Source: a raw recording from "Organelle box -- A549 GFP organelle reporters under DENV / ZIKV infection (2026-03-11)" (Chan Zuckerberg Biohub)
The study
Live A549 human lung adenocarcinoma cells, each well carrying one GFP-tagged organelle marker, were imaged in 3D every 6 h on a spinning-disk confocal, either uninfected (two wells) or infected with dengue or Zika virus. The collection allows organelle reporters to be compared across these conditions.

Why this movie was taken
It is one of 9 fields from dengue-infected well C1 with the MAP1LC3B marker; it was not selected for what it shows. Left panel: GFP-MAP1LC3B (autophagosome marker), maximum projection that may not span the whole cell depth, gamma 0.7, brightest parts may saturate. Right panel: label-free phase of the same field, one plane. Scale 0.353 µm per pixel. Only 4 frames, at 0, 6, 12 and 18 h after the first; filming began a few hours after virus was added, exact time and dose not given. No channel shows which cells are infected. Cells may move, divide or detach unseen between frames. Bleaching, drift and focus are uncorrected. Contrast is fixed across the marker's movies; fields of one well may overlap and are not independent replicates.

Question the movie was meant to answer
Do the distribution and brightness of GFP-MAP1LC3B, and the cells' number and appearance, change over 18 h in the dengue-infected well, and does this differ from uninfected wells?

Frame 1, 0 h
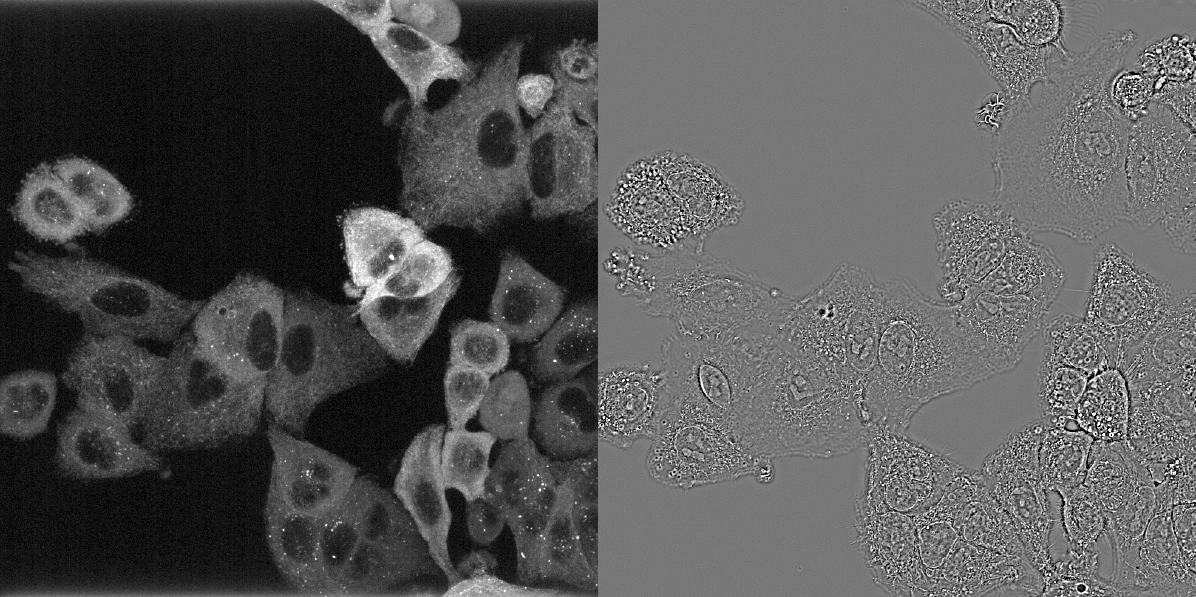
These A549 lung epithelial cells carry GFP-MAP1LC3B, which reports where LC3B sits. Unlipidated LC3B is diffuse through the cytosol; when autophagy starts, it is coupled to phosphatidylethanolamine on growing autophagosome membranes and gathers into puncta, which clear after fusion with lysosomes. Puncta therefore count a balance of formation and removal, not flux. In other work, dengue replicates on remodelled ER and both induces and exploits autophagy, including lipid-droplet breakdown, so the experiment asks whether this balance or cell survival shifts.

A few hours after virus was added, most cells look to be in a low-autophagy state: LC3B is mainly diffuse in the cytoplasm and weaker over nuclei, with sparse puncta. Cells of the lower clusters hold more puncta, and one central cell has a small cluster beside the nucleus plus a vacuole with an LC3B-positive rim next to an LC3B-free one, possibly a membrane-bound compartment acquiring LC3. The brightest cells are compact, so thickness and unequal reporter expression probably explain much of their signal. The cells form spread, attached islands with open substrate between them, along with a few rounded cells and some debris. Nothing here identifies infected cells, and these differences could equally predate the virus.

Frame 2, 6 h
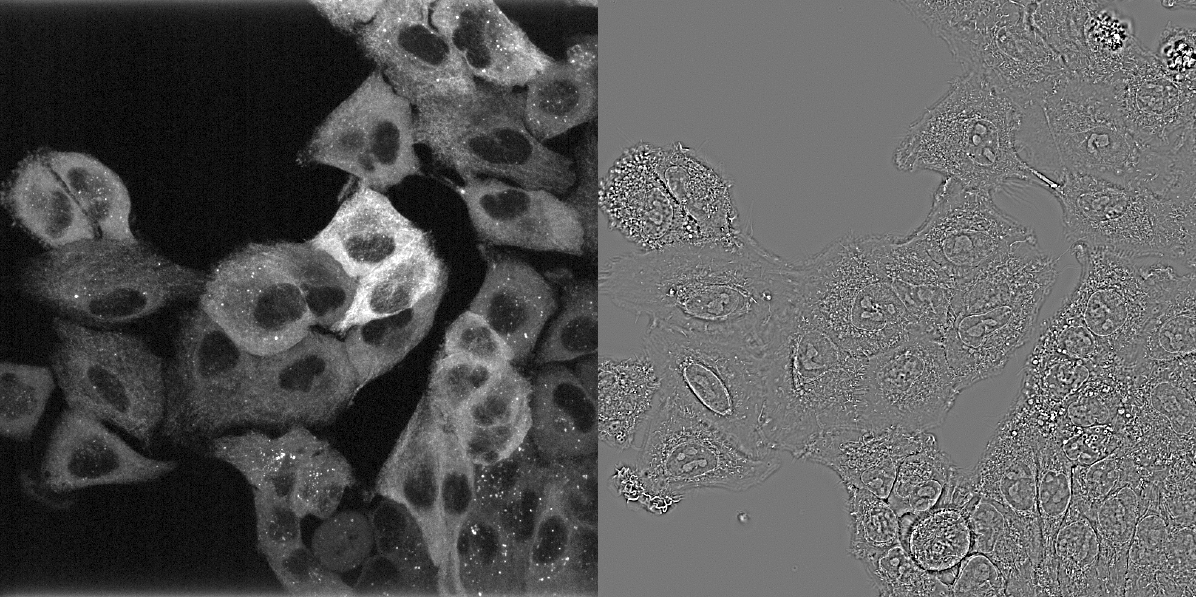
Over these six hours the cells mainly spread, migrate and tighten their islands, with no sign of widespread cell death. The brightest central cells have flattened and joined the neighbouring sheet, yet they remain the brightest, so high reporter expression, more than thickness alone, probably sets them apart. Their LC3B now looks fibrous, perhaps because some associates with microtubules, as its name implies, and the large spot over one nucleus is gone.

Autophagy appears to shift in only some cells. Two neighbours at the upper edge of the lower cluster and several lower-right cells carry more and brighter LC3B puncta, as does a newly flattened cell at the top, consistent with more autophagosome formation or slower lysosomal clearance. Deeper cells of the lower cluster do not follow, and most others keep diffuse LC3B and sparse puncta. The LC3B-rimmed vacuole is no longer evident, so its fate is unknown.

Two smooth rounded cells seen at 0 h, one at the top and one in the right-hand group, have given way to flattened cells, and a lower cell has now become a smooth sphere with dim, diffuse LC3B. Mitotic rounding could explain all three, and few puncta would fit, since autophagosome initiation is repressed in mitosis (PMC7138195). The dense, granular bodies near the top, one of them almost without LC3B signal, look more like dying cells or remnants. Dengue could contribute to the puncta, but the lower clusters were already punctate, and crowding is an alternative.

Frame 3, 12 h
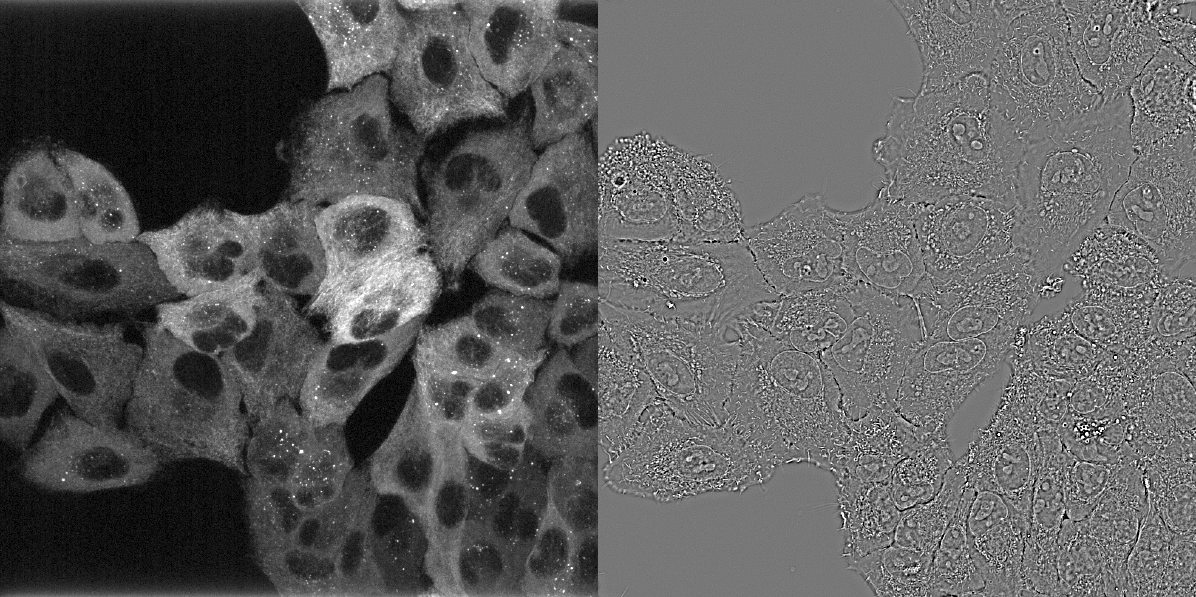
The cells keep growing and closing ranks rather than dying: the islands extend toward each other, and the channel between the central and right-hand groups shrinks to a slit. The moderately bright central cell is replaced by two smaller neighbours of similar reporter level, probably daughters of a division between frames. The smooth sphere in the lower cluster is gone and flattened cells occupy its place, which favours mitotic rounding over death, though detachment is possible. The dense bodies near the top no longer lie over the cells, so they were probably shed or carried out of view.

Autophagy still varies cell by cell. The cell above the brightest pair has spread and now shows many small, scattered LC3B puncta, suggesting more autophagosomes, although flattening also makes puncta easier to resolve. The compact, moderately bright group across the slit, mostly diffuse at 6 h, now holds several large LC3B puncta, and cells at the top carry puncta beside their nuclei. Large puncta persist in the two upper-edge cells of the lower cluster, while the lower-right cells show roughly half as many as at 6 h. Accumulation is therefore neither uniform nor steadily progressive; some cells build up LC3B-marked vesicles while others clear or disperse them. The brightest pair retains fibrous LC3B, consistent with cytoskeletal association, and spread cells at the top show a similar texture. A dengue effect remains unproven: spreading, crowding and infection could each alter these puncta.

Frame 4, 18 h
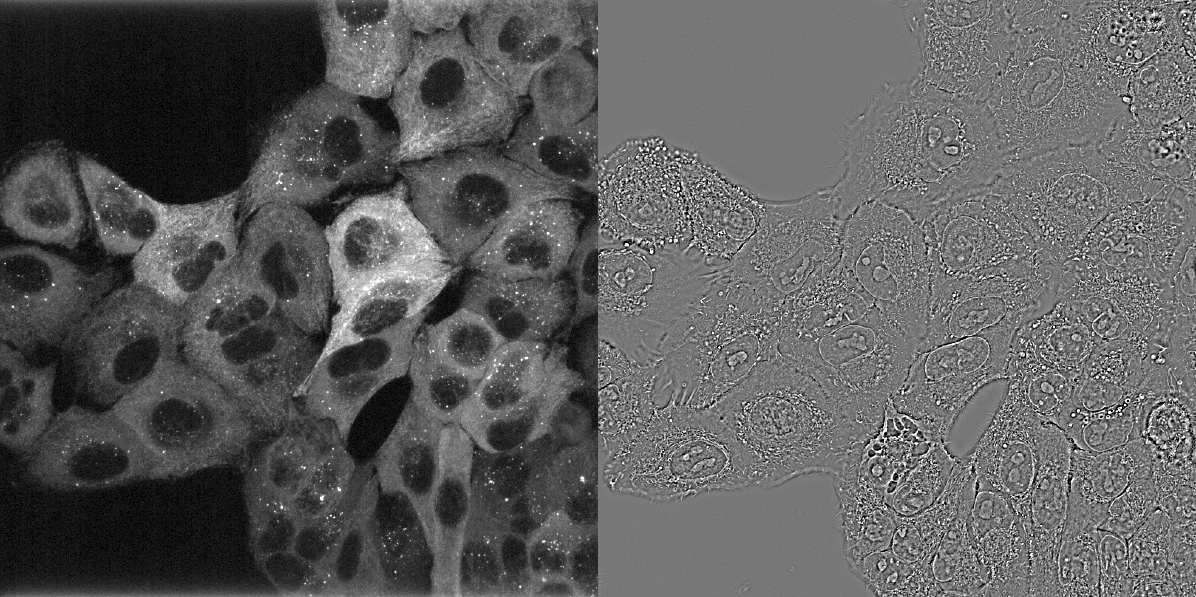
LC3B gathers into larger, brighter puncta in the flattened cell above the brightest pair, some grouped beside the nucleus and others nearer the free edge. Because this cell was already spread at 12 h, easier resolution alone explains the change less well. More autophagosome formation, slower lysosomal clearance or clustering of existing vesicles could each produce it. Large puncta persist in the group across the slit and are conspicuous again in the lower-right cells, so autophagic load fluctuates between cells, and many others remain mostly diffuse.

The islands stay attached while neighbours rearrange. The lower cell of the brightest pair elongates, trailing a thin process, and dims, while the upper one keeps its brightness; stretching and thinning therefore explain the loss better than bleaching. The two suspected daughters keep strongly lobed nuclei, possibly from imperfect chromosome segregation, though such nuclei are also common in uninfected wells. The lower one appears to have spread and dimmed.

Phase now shows coarse vacuoles, about 2.5 to 6 µm across, in one of the two punctate cells at the top of the lower cluster. They exclude LC3B without bright rims, and this cell holds fewer puncta than at 12 h, so they do not look like LC3B-coated compartments; swollen organelles or fluid trapped between overlapping cells are both possible. A rounded, granular cell with dim LC3B at the right could be dividing or dying. The dark granules at the upper right lie over cells whose nuclei and LC3B look normal, so they may be debris or inclusions. Stress, if present, is local, and nothing here ties it to dengue.

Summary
LC3B is diffuse in the cytosol until it is lipidated onto autophagosome membranes, where it forms puncta that disappear after fusion with lysosomes. Puncta therefore show the balance between formation and clearance. At 0 h most of these A549 cells held diffuse LC3B with sparse puncta, though the lower clusters were already more punctate. By 6 h the cells had spread and tightened their islands; two upper-edge cells of the lower cluster and several lower-right cells carried more and brighter puncta. By 12 h the islands had nearly met, a smooth rounded cell had been replaced by flattened ones (probably after mitosis), the cell above the brightest pair showed many small puncta, the group across the slit had gained large ones, and lower-right puncta had fallen. At 18 h puncta above the brightest pair were larger and brighter, lower-right puncta had recovered, and the lower cell of the brightest pair had stretched and dimmed. Coarse, LC3B-poor vacuoles appeared in one punctate lower-cluster cell. Autophagic load thus shifted cell by cell while the population kept spreading and probably dividing. Six-hour gaps leave cell identities and unseen events uncertain.

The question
The movie answers partly. LC3B distribution changes in individual cells, but the field as a whole hardly does: distinct LC3B spots stay near 17 to 18 per 1,000 µm² of cell area. The brightest class rises from about 5 to 8, within the 5.5 to 10 seen across three uninfected fields, which also contain strongly punctate cells. Spot counts include some fibrous texture in bright cells, so they are approximate. Typical cell brightness shows no clear trend. Cells cover about 49, 58, 68 and 70% of the field at the four times, and nuclei rise from roughly 38 to 47 by eye, through division or migration, without widespread loss; the three uninfected fields also fill in (27 to 43%, 38 to 59% and 41 to 55%). No dengue-specific change is therefore evident here. The comparison remains weak: it uses few fields and one dengue well, infected cells are unmarked, and a modest effect or one confined to a minority of cells would be missed.

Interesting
1. The brightest cells show fibrous LC3B from 6 to 18 h, and other spread cells, including some in uninfected wells, show a fainter version. LC3 binds microtubules (PMC2843706), so association with them, made easier to see by high expression and flattening, could explain it without infection. The texture is fairly clear; the cause is a guess. Co-imaging tubulin, brief nocodazole and a lipidation-deficient LC3B (G120A) would test it.

2. Several central cells have strongly lobed or clustered nuclei at 12 and 18 h, including two suspected daughters. Faulty chromosome segregation is possible, but uninfected fields hold many similar nuclei, so ordinary A549 irregularity is the simpler explanation. Confidence in a division fault is low. A histone reporter imaged every few minutes, in infected and uninfected wells, would show whether divisions fail.

3. Vacuoles appear in two settings that look different: one with an LC3B-positive rim at 0 h, and a coarse group at 18 h that excludes LC3B and lacks rims. The first could be an endolysosome with LC3B joined to its single membrane, which depends on the ATG16L1 WD40 domain (PMC5813257); the second could be swollen ER or endosomes, a dying cell, or fluid between overlapping cells. Confidence is low. LAMP1, ER, membrane and viral-antigen markers would separate these, and an ATG16L1 WD40 mutant would test the rim. Bafilomycin A1 could test autophagic flux separately.

